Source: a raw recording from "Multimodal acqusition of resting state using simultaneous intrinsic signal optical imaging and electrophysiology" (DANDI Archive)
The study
The sensorimotor cortex of two anaesthetised squirrel monkeys was recorded at rest over 35 sessions, with intrinsic signal optical imaging and a 32-channel linear electrode array at the same time. The pairing allows spontaneous blood-related fluctuations to be compared with local neural activity.

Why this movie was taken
It is one recording of that collection, not chosen for an event. Adult male monkey W, 6 years old; array in motor/premotor cortex; no stimulus. Imaging is label-free, in 630 nm reflected light, and does not resolve single cells. Left: a still reference photo of the surface vessels, repeated in every frame. Right: reflectance change (dR/R); mid-grey is none, darker usually means more deoxygenated haemoglobin, brighter less. This is a slow, indirect sign of neural activity. Harsh black-and-white speckle is likely glare, electrode or noise. The authors' processed signal, apparently filtered to slow fluctuations, is shown at fixed contrast, -0.031% to +0.031%, with light smoothing. The 160 frames cover 0 to 159 s of clip time, about 1 s apart, each averaging two raw frames (445-764 of 1810, taken at 2 Hz). No motion correction was added; the scale is not recorded, the view may be rotated or mirrored, and the electrode signals are not shown.

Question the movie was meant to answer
Does reflectance fluctuate across the cortical surface at rest and, if so, where, how fast and with what spatial pattern?

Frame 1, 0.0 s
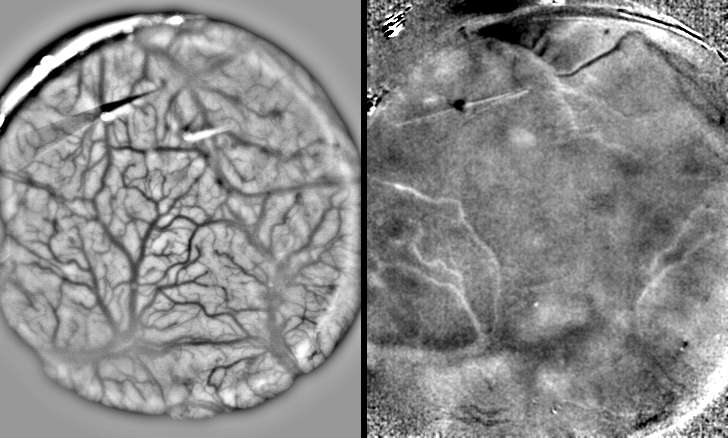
The system is a living sheet of sensorimotor cortex in an anaesthetised squirrel monkey, its neurons and astrocytes supplied through pial arteries, penetrating arterioles and capillaries and drained by surface veins. In cortex generally, neurons and glia signal to arteriolar smooth muscle and capillary pericytes. Vessels dilate, and oxygenated inflow usually outpaces oxygen use, washing deoxyhaemoglobin toward the veins. Arteriolar tone also oscillates on its own near 0.1 Hz, and breathing and blood pressure move the whole bed. With no stimulus, the recording asks how this blood signal wanders at rest; it cannot by itself separate neural from vascular causes.

At this moment the cortex is already uneven. Most parenchyma sits near its reference level, with soft patches either side of it, while several branches converging on the two large lower vessel trunks are brighter, consistent with less deoxyhaemoglobin. Their convergence suggests draining veins carrying better-oxygenated blood, although a change in vessel calibre could do the same. One vessel near the upper confluence is instead dark, so the vascular territories are not all in the same phase. A pale patch borders a dark band between the lower trunks, probably a local difference in blood volume or oxygenation. One frame cannot show whether these patterns are fluctuating.

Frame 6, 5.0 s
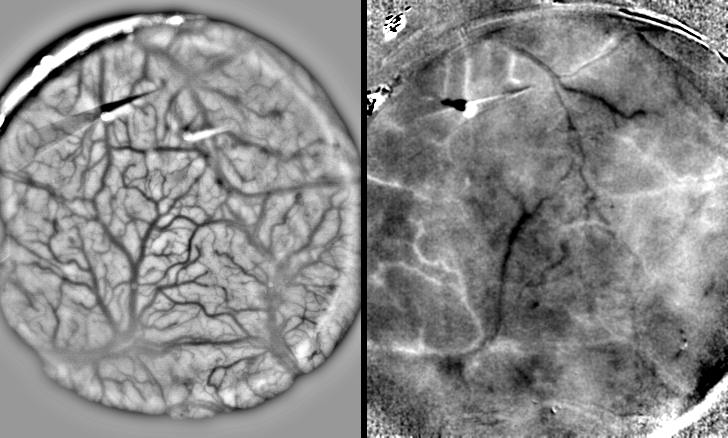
The cortex is redistributing blood oxygen or volume vessel by vessel, and answers the open question: these patterns fluctuate at rest, within seconds. A central branch draining toward the lower confluence, near neutral at first, darkens from about 2 s, first in its upper part and then along its length. Its fine tributaries and the nearby tissue darken too, so that territory is probably delivering more deoxyhaemoglobin to its vein, through higher oxygen use or reduced inflow; a fuller vein would look similar.

Meanwhile tissue and vessels on the other lower trunk's side brighten, suggesting better-oxygenated outflow or less blood there. Near the upper confluence, the vessel that was dark turns bright while its neighbour turns dark. Branches beside the dark vein stay bright although they join the same trunk. Territories therefore differ from one another, through regional arteriolar tone or metabolism. Their opposite signs do not exclude a shared pressure or breathing swing underneath, because the processed signal averages almost zero over the field, so brightening in one place is balanced by darkening elsewhere. Neural involvement is undetermined.

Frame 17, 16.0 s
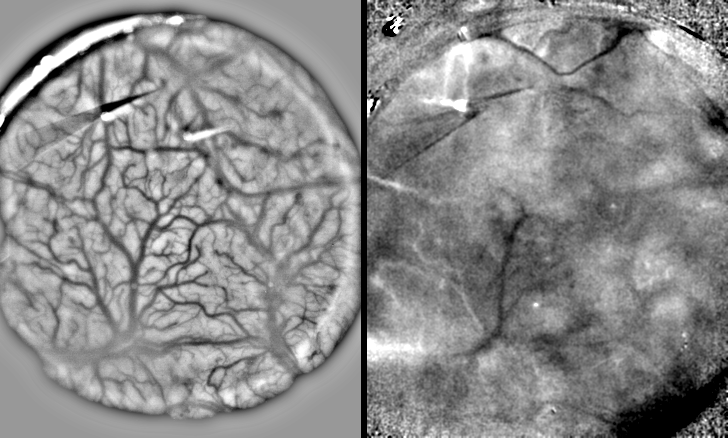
The cortex relaxes from its earlier contrast and then partly rebuilds it, so a territory's blood state is reversible over about ten seconds. The central vein, dark at 5 to 7 s, fades into its surroundings by about 10 to 12 s, then darkens again by 16 s, more weakly. Deoxyhaemoglobin or blood volume there probably fell and then rose. One return does not establish a rhythm, and this spacing lies at the fast edge of what the slow filtering leaves in the signal, so arteriolar vasomotion near 0.1 Hz can be neither claimed nor excluded.

The other trunk's side loses its broad brightness and breaks into small patches, while upper central tissue brightens from about 12 s; a straight edge there makes some of that suspect. Near the upper confluence, one branch turns from bright to dark by about 10 s as its neighbour fades later. Paired bright and dark edges midway suggest vessel movement or calibre change, so oxygenation alone need not explain that reversal, or the similar one I noted earlier.

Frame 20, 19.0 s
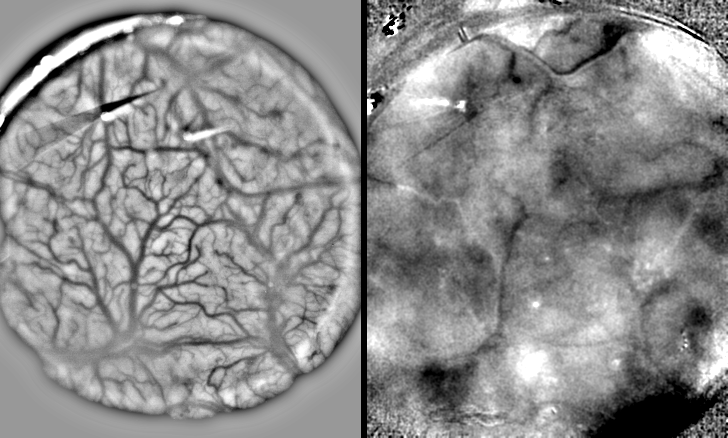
The cortex is shifting its deoxygenated blood load from the central territory to the other trunk's side. The central vein, dark again at 16 to 17 s, pales from 18 s, most clearly along its lower length. The dark tissue band between the two lower trunks dissolves, and a compact patch below it brightens steadily. Arterioles there have probably opened and washed out deoxyhaemoglobin, although lower blood volume would also brighten the tissue.

Over the same seconds, the large vessel crossing the other trunk's side darkens along its length with tissue beside it, and that trunk develops a dark curved margin. A thin branch above the trunk brightens, so neighbouring vessels still differ in sign. These gradual changes fit regionally timed vascular tone or metabolism, though a global swing cannot be judged from a signal whose field average stays near zero. The central vein's two dark phases lie about 12 s apart, too few cycles to call a rhythm.

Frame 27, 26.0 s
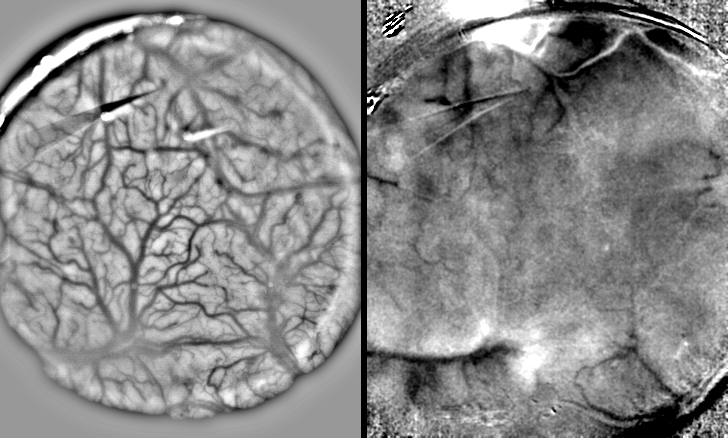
The central cortex evens out while the vessels at its margins take over the contrast. The central vein's remaining dark upper segment fades by 22 s, and the dark crossing vessel and tissue on the second trunk's side pale by 26 s. Inflow and oxygen use have probably come closer to balance across these territories, though matched volume changes would look similar.

On the opposite flank, a different transverse vessel, which joins the central vein above the lower confluence, brightens along its length from 20 s, peaks near 22 to 24 s, then fades. It may carry a brief pulse of better-oxygenated blood, or narrow briefly. At the upper confluence, converging branches darken progressively from 21 s while the adjoining one turns bright.

Paired bright and dark edges emerge along a lower trunk as lines sharpen beside the electrode, suggesting slight tissue movement there, which less easily explains the broad tissue fading.

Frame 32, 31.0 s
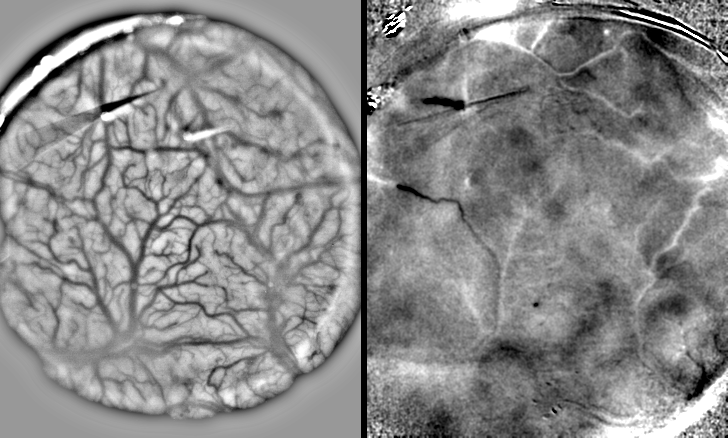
The cortex's veins now carry blood of differing oxygenation into shared outlets. The flank's transverse vessel, bright at 22 to 24 s, reverses and darkens from 27 s, first in its lateral part and then along its course to the central vein. The central vein itself pales by 30 to 31 s. Below their junction, dark and bright lines run side by side, each matching its tributary's sign, so two streams are possibly flowing without mixing, as laminar flow in a small vein would allow. Sideways movement could also pair bright and dark edges, but other surface vessels show almost no such relief at this moment, which favours the streams.

On the opposite side, a branch brightens from its outer segment at 28 s to the second trunk by 30 to 31 s, suggesting better-oxygenated outflow, or narrowing. Tissue beside it darkens in compact patches, so that blood probably comes from another territory upstream.

Between the lower trunks, the bright tissue patch fades and dark bands form, consistent with deoxyhaemoglobin or blood volume rising there again.

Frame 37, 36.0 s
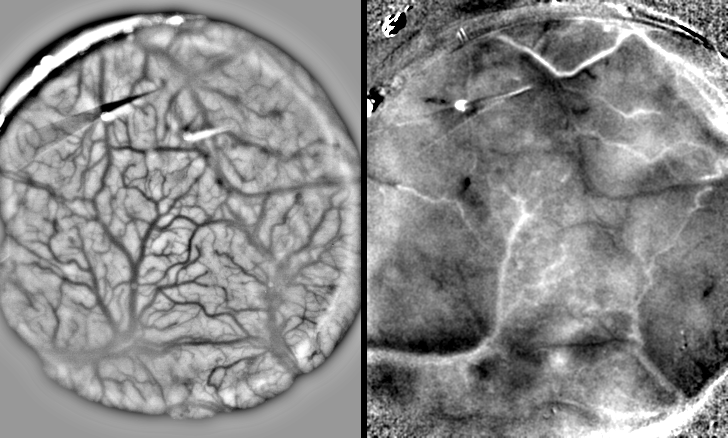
The central cortex now sends better-oxygenated blood into its vein, while the neighbouring flank goes the other way. The central vein brightens from 32 s, strongest where its upper tributaries meet, and side branches and surrounding tissue brighten with it from 33 s. Arterioles there have probably dilated and inflow outpaced oxygen use, though reduced blood volume is possible. Flank tissue darkens gradually through 36 s, suggesting more deoxyhaemoglobin.

The central vein's bright line continues into the lower trunk, bordered by a dark band on the flank side. This resembles unmixed streams from two territories. The earlier dark line beside the central vein also vanished as the transverse vessel lost its darkness by about 34 s, supporting that reading. But electrode glare flips sign over the same seconds, so movement may contribute, including to the transverse vessel's thin bright line by 36 s.

No third dark phase followed near 28 to 29 s, so the central vein's two earlier dark phases do not extend into a rhythm.

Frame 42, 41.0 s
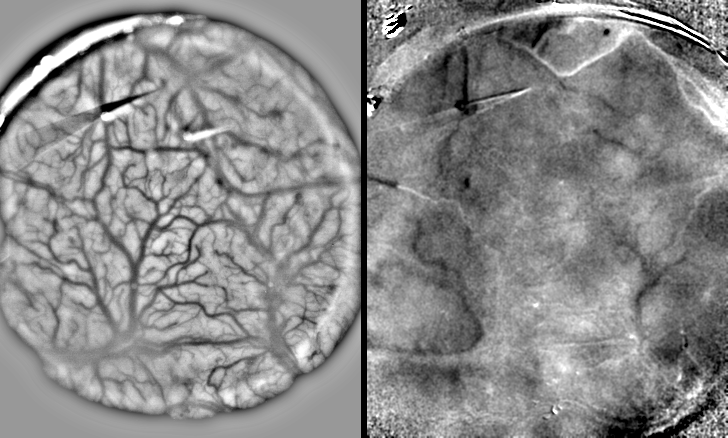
The cortex lets the central territory's oxygenated pulse pass while the flank recovers. The central vein fades from 37 s, almost into its surroundings by 41 s, though nearby tissue stays modestly bright, so inflow and oxygen use there are probably rebalancing.

Flank tissue beside the lower confluence pales from about 38 s, but the branch draining it now stands out as a dark curving line. Likewise, the second trunk's branch turns from bright to dark by 40 to 41 s, just as the dark tissue lateral to it lightens. Tissue leading vein by a few seconds suggests deoxyhaemoglobin being flushed downstream, consistent with capillary-to-vein transit; venous filling could look similar.

The lower trunk's bright line and dark border weaken together, as expected if their feeding streams became more alike. Electrode glare flips again near 38 s, and the transverse vessel's thin bright line persists, so movement may still shape the narrowest lines.

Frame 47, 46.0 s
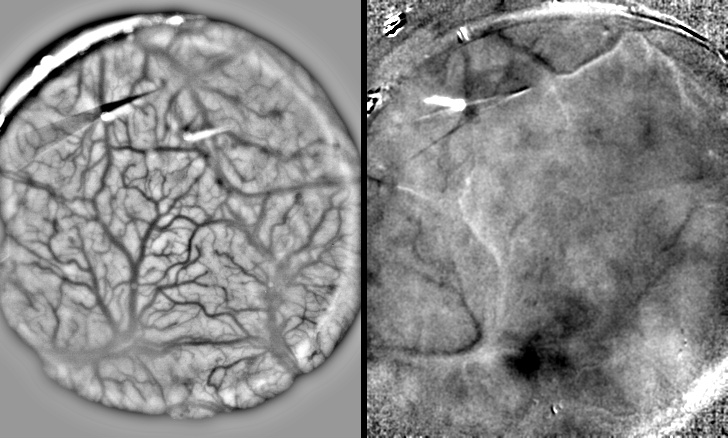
The cortex between the two lower trunks develops its most intense local darkening so far. A spot beside the lower confluence, faint at 42 to 43 s, deepens each second to 46 s, with weaker patches joining it. Deoxyhaemoglobin or blood volume there is probably rising, perhaps because oxygen use outpaces inflow or blood pools. Its diffuse edge spans tissue and small vessels, so it is not just one vein filling. Local neural activity could drive this, but cannot be inferred without the electrode signals.

On the flank, tissue pales while its curving branch stays dark; the adjoining tributary of the central vein brightens from 44 s, then down toward the confluence by 46 s, suggesting better-oxygenated outflow.

The second trunk's dark branch peaks near 42 to 43 s and fades, its lower stem before its upper arms. A bolus flushed downstream should clear upstream first, so this weakens my transit reading there. Electrode glare also surges, but movement poorly explains the spot's broad, steady growth.

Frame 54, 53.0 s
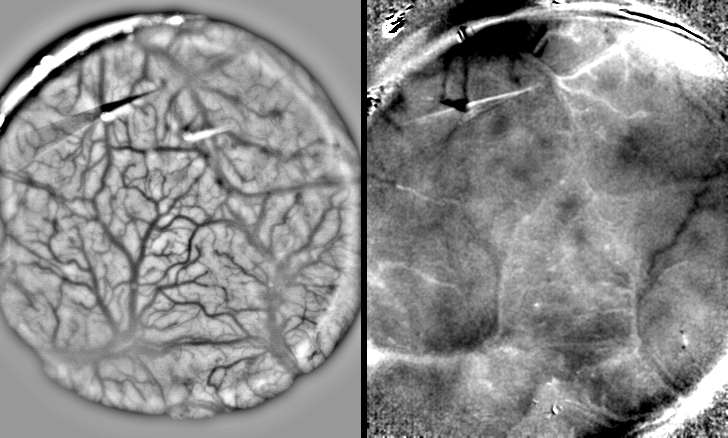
The cortex clears its most intense dark focus while strong blood contrast moves to the second trunk. The spot beside the lower confluence holds to 48 s, breaks into a weaker, broader patch by 50 s, and by 53 s its own site has turned pale, with only a faint dark band left between the trunks. Local inflow has probably overtaken oxygen use, or pooled blood has drained.

The second trunk's branch, fading at 46 s, darkens again from 47 s, is strongest around 49 to 51 s and then weakens. A vessel path from the upper confluence brightens downward, reaching that trunk by 50 s, then fades in its middle by 53 s. The trunk's neighbouring bright and dark lines again suggest unmixed streams, although calibre changes could contribute.

The lower trunk on the flank turns bright as nearby tissue darkens, so tissue and large vessels are out of phase. Upper lateral tissue darkens progressively. Simultaneous opposite swings at the window margin and electrode suggest movement there, making marginal signals less trustworthy.

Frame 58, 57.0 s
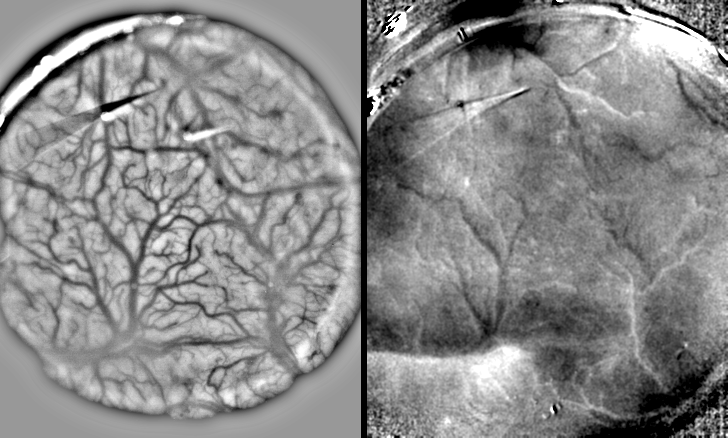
The cortex moves its deoxygenated load out of the upper lateral tissue toward the lower confluence, while the second trunk changes its supply. The dark focus in the upper lateral tissue fades between 55 and 57 s as thin vessels around it darken, which could be deoxyhaemoglobin draining downstream. Tissue on the flank beside the lower confluence darkens to about 56 s, suggesting rising deoxyhaemoglobin or blood volume.

A fan of dark branches into the lower confluence emerges from 55 s, with the transverse vessel's path, the central vein and its other upper tributary by 57 s. Vessels across much of the field take on the same paired bright and dark relief over these seconds, as a small sideways movement would produce, so the fan cannot be read safely as blood washing from tissue into veins.

The second trunk's dark lateral branch vanishes by 55 s. Its medial branch then darkens as another lateral branch brightens, and the trunk becomes bright along its length, suggesting that better-oxygenated outflow may now dominate there. Between the trunks, a diffuse dark band deepens, so the earlier clearing was not lasting; this broad change is harder to blame on movement.

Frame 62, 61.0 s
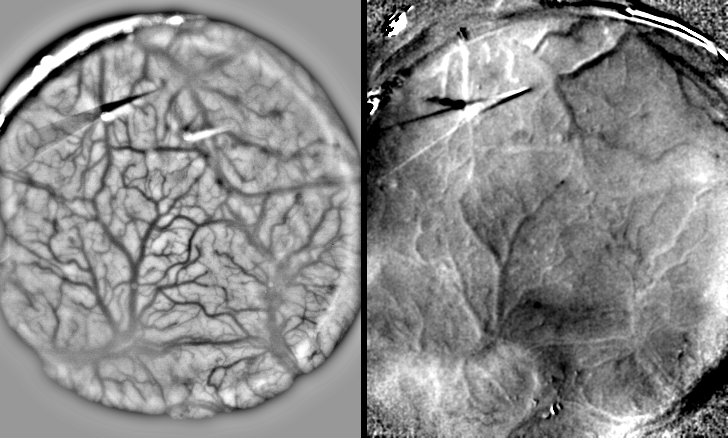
The cortex clears deoxygenated blood from the flank while the central territory darkens. Flank tissue beside the lower confluence pales steadily, the transverse vessel's dark path fades, and the flank branch entering the confluence turns from dark to faintly bright by 61 s. Inflow there has probably overtaken oxygen use. The central vein instead darkens, especially its upper medial tributary, which by 60 to 61 s stands out to a dark point where a deeper vein may surface. A thin bright line runs along the trunk's other wall, and vessels across the field show the same relief, so sideways movement accounts for part of this darkening. Tissue between the upper branches darkens at about the same time, so some added deoxyhaemoglobin or venous volume remains likely.

The second trunk's bright stem fades as lateral tissue and branches brighten, suggesting its earlier oxygenated pulse has mostly passed. Near the upper confluence, the bright branch fades while the descending vessel darkens. A vessel above it develops paired bright and dark edges as the electrode signal reverses, so movement probably contributes there too, but poorly explains the flank tissue's broad recovery.

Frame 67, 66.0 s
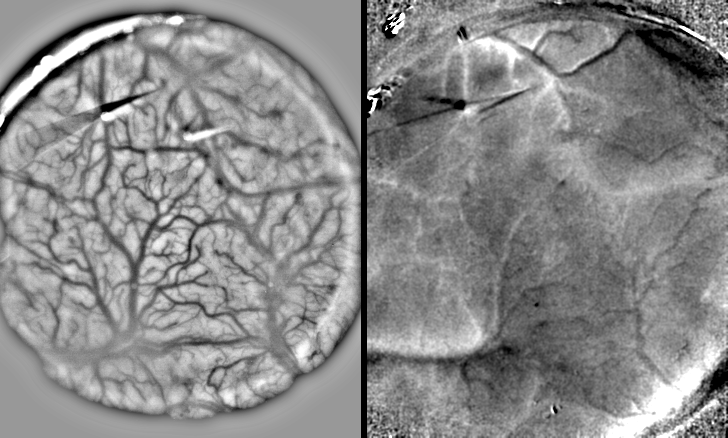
The cortex slowly clears the dark band between its two lower trunks while the second trunk's drainage turns dark. The band pales steadily from 62 s but keeps nearly half its darkness at 66 s. A fine tributary leaving it stays dark, and the second trunk's stem reverses to dark by 64 s and remains so. Deoxyhaemoglobin is probably washing from tissue into that outlet. The band cannot be the only source, because the trunk's lateral branch also turns from bright to dark, from territory where no comparable dark patch came first.

The central vein at 63 to 64 s is bright along one wall and dark along the other, then both lines fade. The whole vessel tree shows this relief, so the vein has probably shifted slightly sideways rather than filled with better-oxygenated blood, while tissue between its upper branches stays somewhat dark.

The flank's lower trunk develops a broad bright side and a dark opposite margin. Better-oxygenated flank blood beside a darker stream could look like this, but so could the same movement. The vessel descending from the upper confluence brightens again by 66 s.

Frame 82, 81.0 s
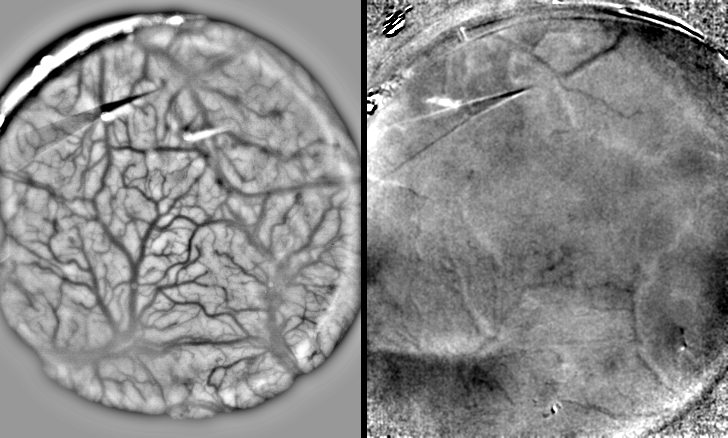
The cortex sends a brief, intense dark pulse through the flank's transverse vessel. By 71 s the vessel is dark along its path into the central vein; its lower path fades from about 74 s, its middle from 77 s and its lateral part only after 78 s, and the pulse is mostly gone by 81 s. Flank tissue beside it hardly darkens meanwhile, so the blood was probably deoxygenated upstream, or the vessel briefly filled. Downstream clearing first is not what a simple passing bolus should do, and the abrupt bright segment at the margin leaves calibre change or movement possible.

Tissue between the lower trunks loses its remaining darkness by about 69 s and pales on through 74 s. The second trunk's dark stem follows, turning bright by 78–81 s, consistent with deoxyhaemoglobin washing out. Its lateral territory then darkens from 78 s, and tissue below the flank trunk by 81 s, so the load reappears elsewhere. Window-margin and electrode reversals make the outermost changes less certain.

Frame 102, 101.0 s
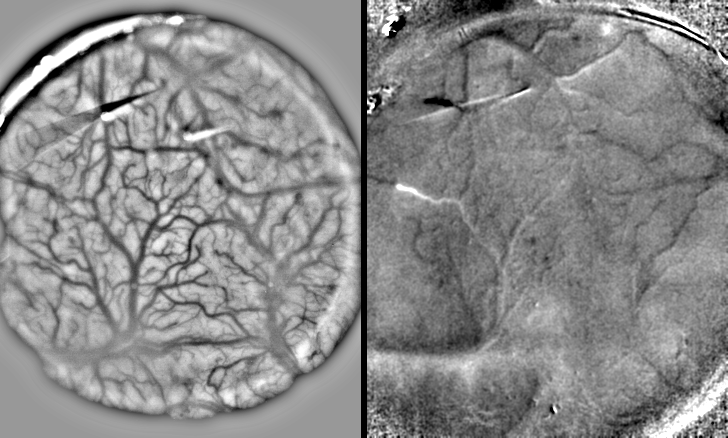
The cortex flushes the tissue between its lower trunks, then hands the contrast back to its vessels. That tissue brightens to a broad peak around 88 to 91 s and mostly fades by 98 s, so inflow probably outran oxygen use before rebalancing, though a dip in blood volume would look similar. Just above it, a dark patch narrows to a few dark points, perhaps venules rising to the surface.

The second trunk's bright stem and dark border peak near 84 s and fade by 88 s. Lateral tissue, dark until about 84 s, then pales, and its branch darkens through 94 to 101 s. About ten seconds is long for simple transit, so venous filling or a separate upstream source is likelier than washout from that tissue.

The transverse vessel, faintly dark at 88 s, turns bright along its length almost together between 90 and 94 s, most strongly in its outer part, which then stays bright after the lower path fades. This does not look like a bolus travelling downstream. Nearby flank tissue shows no matching brightening, so better-oxygenated blood from upstream or narrowing is likelier. Electrode glare reverses too, leaving movement possible.

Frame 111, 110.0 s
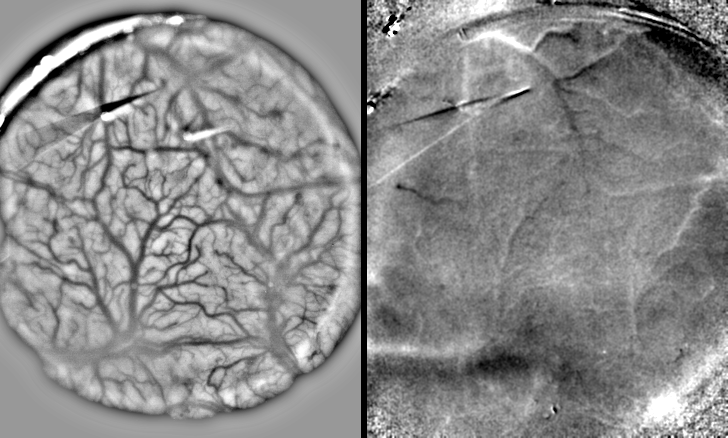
The cortex swings through a near-neutral state and comes out with much of its vascular pattern inverted. By 106 to 107 s most vessels match their surroundings. By 110 s the central vein's upper part and the transverse vessel's outer part have gone from bright to dark, and the second trunk's lateral branch from dark to bright. Such distant vessels reversing together suggests a shared driver, perhaps systemic pressure or slow vascular tone. The electrode's edges reverse too, so movement could produce much of the narrow-line contrast, and I gave too much weight to separate oxygenated streams.

Tissue changes are harder to blame on movement. The flank's dark patch mostly pales by 108 s, so inflow there has probably overtaken oxygen use. A diffuse dark focus grows beside the lower confluence from 106 s, and lateral tissue darkens from 107 s, suggesting rising deoxyhaemoglobin or blood volume. The lateral branch brightens beside that darkening tissue, so it is not simply draining it, although the nearby margin is unreliable.

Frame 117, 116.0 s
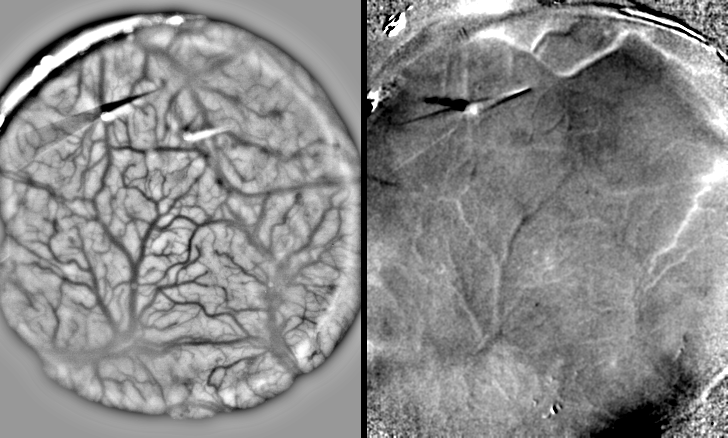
The cortex clears deoxygenated blood from its lower and lateral territories and loads it near the upper confluence. The second trunk's lateral branch brightens strongly from 111 s, both arms by 113 to 114 s, and begins to weaken by 116 s. Tissue lateral to it, dark at 110 s, pales mainly after 112 s. The vein leading its tissue argues against simple washout from that patch; better-oxygenated blood from upstream, or narrowing, fits better.

Beside the lower confluence, the diffuse dark focus fades by 115 to 116 s, as do the flank trunk's bright and dark bands, while tissue below brightens. Inflow there has probably overtaken oxygen use.

Below the upper confluence, the descending vessel darkens first, then loses its outline by 116 s within a spreading dark patch, suggesting rising deoxyhaemoglobin or blood volume. The adjoining lateral branch turns bright by 113 s, against its darkening tissue. Electrode and lower-margin signals also change, so movement may contribute to that narrow line, but less readily to the spreading patch.

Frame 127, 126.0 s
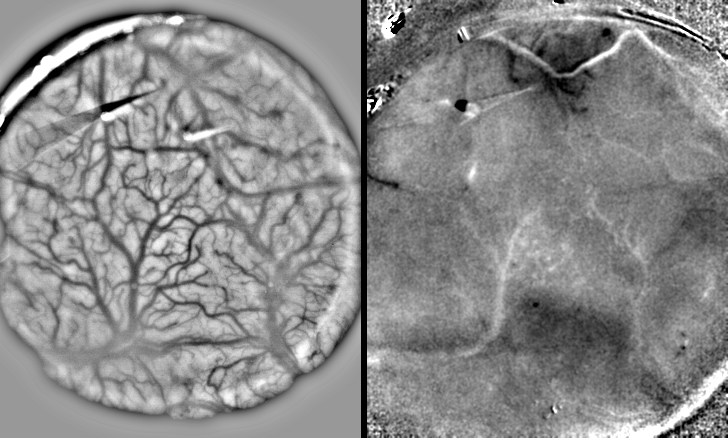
The cortex drains deoxygenated blood out of its upper territory while better-oxygenated blood moves through the central veins. The dark patch below the upper confluence pales steadily from about 117 s and is gone by 126 s. Veins converging there darken from 123 s, forming a sharp dark fan by 126 s, which could be deoxyhaemoglobin washing out, although venous filling would look similar.

The transverse vessel brightens nearly together along its course to the lower confluence between 118 and 121 s, then fades from its outer end while the shared stem stays bright. Upstream clearing first is what a passing bolus should do, unlike the pulse I described at 81 s. The central vein's upper part turns from dark to bright by 123 s, alongside the tissue it probably drains, and then sustains the stem. Electrode glare flips near 118 s, so movement may shape the bolus's onset.

Between the lower trunks, a dark focus appears by 121 s and deepens, suggesting rising deoxyhaemoglobin or blood volume. The second trunk's lateral branch loses its brightness before tissue beside it darkens.

